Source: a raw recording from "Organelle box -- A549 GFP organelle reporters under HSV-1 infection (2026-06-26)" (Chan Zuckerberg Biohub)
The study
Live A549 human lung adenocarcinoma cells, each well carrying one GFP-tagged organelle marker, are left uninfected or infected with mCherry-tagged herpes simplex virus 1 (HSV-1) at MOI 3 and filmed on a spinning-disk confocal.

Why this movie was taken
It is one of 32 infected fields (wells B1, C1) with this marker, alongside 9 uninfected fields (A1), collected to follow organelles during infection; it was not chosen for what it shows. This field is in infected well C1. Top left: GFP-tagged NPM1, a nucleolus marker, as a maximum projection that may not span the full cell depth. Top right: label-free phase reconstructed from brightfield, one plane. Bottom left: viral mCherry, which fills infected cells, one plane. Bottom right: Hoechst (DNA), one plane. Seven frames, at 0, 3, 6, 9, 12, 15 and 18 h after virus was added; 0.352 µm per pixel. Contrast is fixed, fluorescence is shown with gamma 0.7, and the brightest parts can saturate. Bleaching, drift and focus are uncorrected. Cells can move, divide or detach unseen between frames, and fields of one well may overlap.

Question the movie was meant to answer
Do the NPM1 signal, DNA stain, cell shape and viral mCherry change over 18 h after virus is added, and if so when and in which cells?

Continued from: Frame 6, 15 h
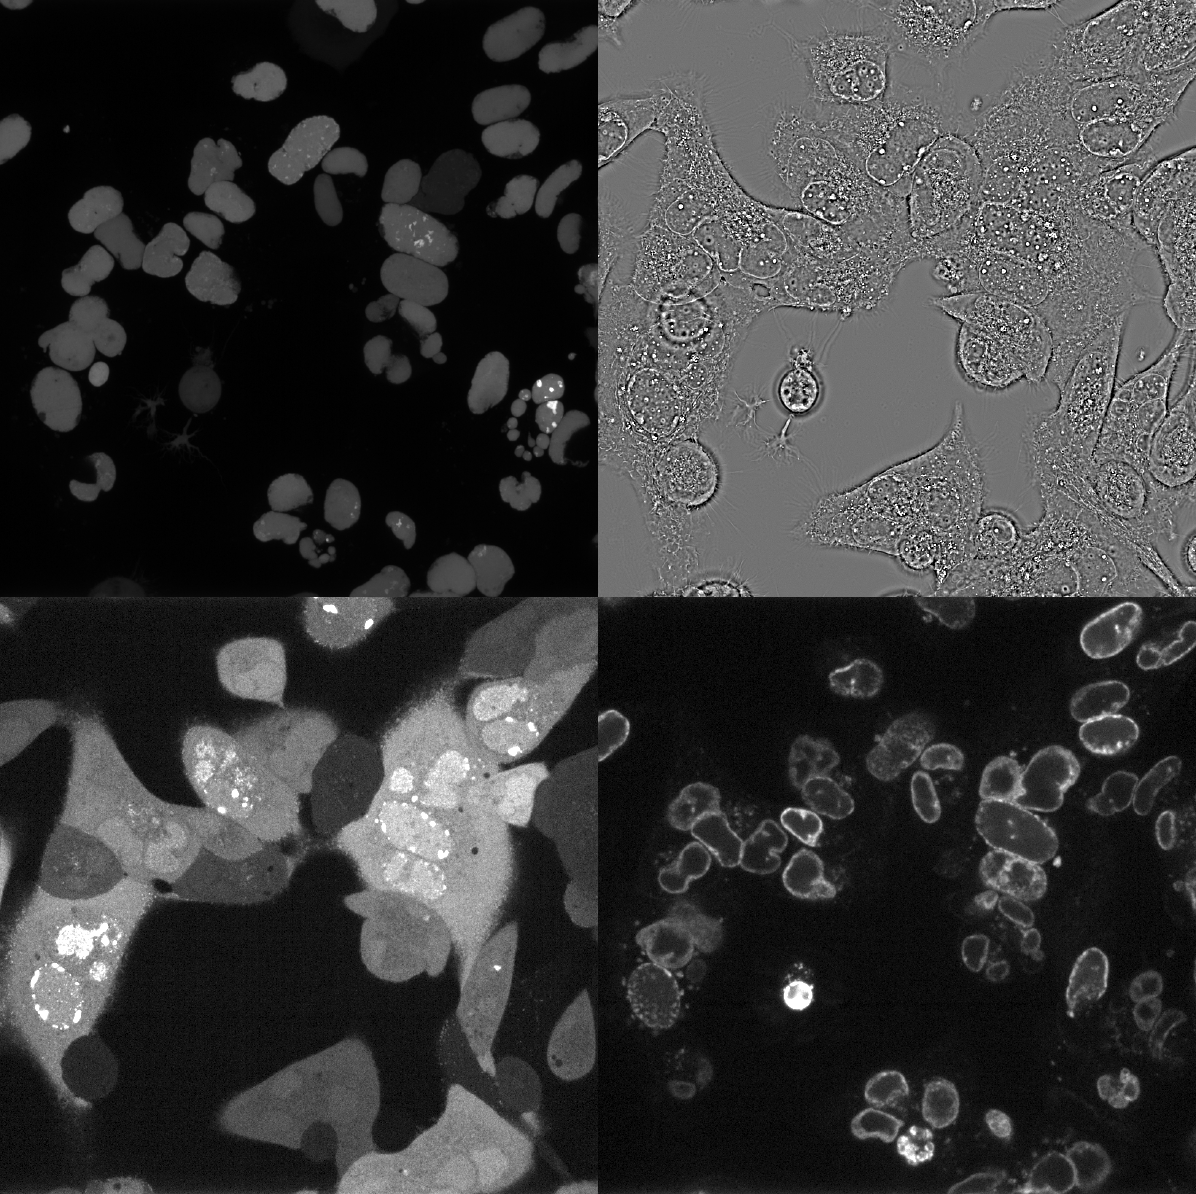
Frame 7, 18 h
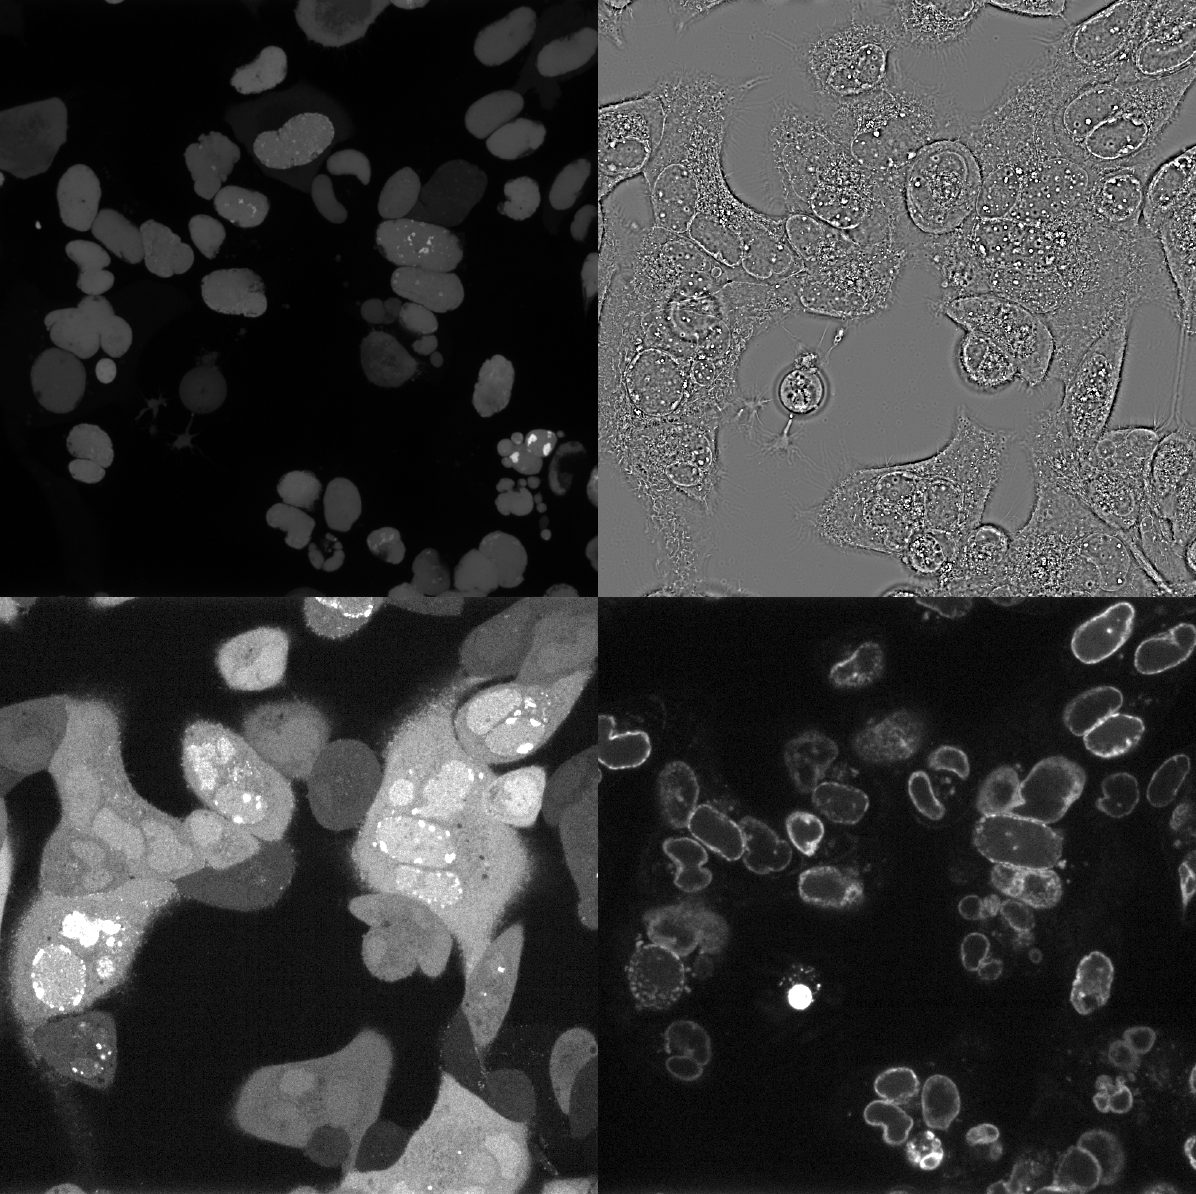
Nuclear compartmentalization is weakening in more infected cells. NPM1 fills the polygonal body of a cell at the field edge, though its Hoechst rim remains closed, rises in the body that was leaking at 15 h, and spreads more faintly through a few others, including the cell with the brightest mCherry patches, whose nuclear NPM1 has dimmed. These cells stay attached and keep their mCherry, so nuclear leakage is likelier than rupture of the whole cell. In other work herpesviruses loosen the lamina for capsid egress; altered nuclear transport or early death could also explain it. A few attached cells in uninfected fields also have NPM1 through their bodies, so this location alone does not prove a viral effect.

One member of a rounded pair fills with NPM1 that stops at its own border, although the pair's mCherry looks similar. Matching mCherry is therefore not proof of fusion.

Late structures are still appearing. A dim, rounded cell has reflattened, lost most of its remaining NPM1 clumps and gained perinuclear mCherry puncta, so puncta do not require high total reporter. Mature patches have changed little, while granules in one syncytium have given way to smooth nuclear enrichment, by redistribution or focus.

Most visible cells now express mCherry at some level, yet the micronucleated cell, with little or none, keeps bright nucleoli, and the very large nucleus keeps its NPM1 clumps.

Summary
NPM1 stays in nucleoli while ribosome production sustains them, and HSV-1 rebuilds the same nucleus for its own replication. At 0 h most cells had bright nucleoli, one pair was finishing mitosis, and some nuclei already had diffuse NPM1. By 3 h nucleoli looked lacier and some cells had rounded, still without mCherry. Viral expression became visible at 6 h in one territory, where a very large nucleus had rimmed Hoechst but kept a nucleolus. By 9 h mCherry marked a dozen or more cells, concentrated in several nuclei, and the cells had separated widely. NPM1 dispersed first mainly in strongly positive cells, then across most of the field by 15 h, while more chromatin became rimmed and mCherry formed puncta and patches. Some neighbours came to share even signal, possibly through fusion, but a bright pair of bodies stayed separate. From 15 h, and more widely at 18 h, NPM1 spread into the cytoplasm of several attached cells, suggesting leakier nuclei. A few cells condensed and probably died, but most remained attached.

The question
All four readouts change. mCherry is first visible at 6 h in a few cells and reaches most by 18 h, at very uneven levels. NPM1 nucleolar contrast falls from 3 h. About a third of nuclei lack clear nucleoli at 9–12 h and three quarters at 15–18 h, although the very large nucleus regains visible clumps at 15–18 h. Hoechst rims are convincing from 6 h, in about half of nuclei by 9 h and most by 12–15 h. Rounding starts by 3 h; gaps open by 6 h, peak near a fifth of the field at 12 h and partly close as some cells reflatten. In three uninfected fields nucleoli stay bright for 18 h, mCherry stays absent, gaps close and nuclei become more numerous; two other infected fields repeat the changes seen here. Bleaching and culture stress therefore do not explain them. Cause in a single cell is less certain: diffuse nuclei exist at 0 h and in controls, focus alters Hoechst rims, and mCherry lags infection. In other work the viral protein UL24 is enough to redistribute NPM1 (PMC3019417), but nothing here reports it.

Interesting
1. At 12 h the very large nucleus had only NPM1 specks, yet at 15–18 h it showed bright clumps again while mCherry puncta grew around it. NPM1 may have recondensed on remaining nucleolar or viral material, or the clumps may have left and re-entered the imaged depth. The change is clear, its meaning is not. Full-depth stacks with fibrillarin staining and EU labelling would test this.

2. In the second cluster, one nucleus from 12 h on has beaded Hoechst around its edge, puncta of mCherry in the same ring but mostly not on the beads, and NPM1 leaking by 18 h. The beads could be clumped host chromatin, viral DNA or herniating nuclear envelope. The pattern is clear, but its identity is not; z-stacks with lamin staining and viral-DNA FISH would separate these.

3. The micronucleated cell keeps bright nucleoli at 18 h with little or no mCherry, so bleaching alone cannot explain dispersal elsewhere. It may have escaped or delayed infection, or concentrate NPM1 unusually strongly. Confidence in its meaning is low. ICP4 staining, EU labelling of new rRNA and counts in uninfected micronucleated cells would help.

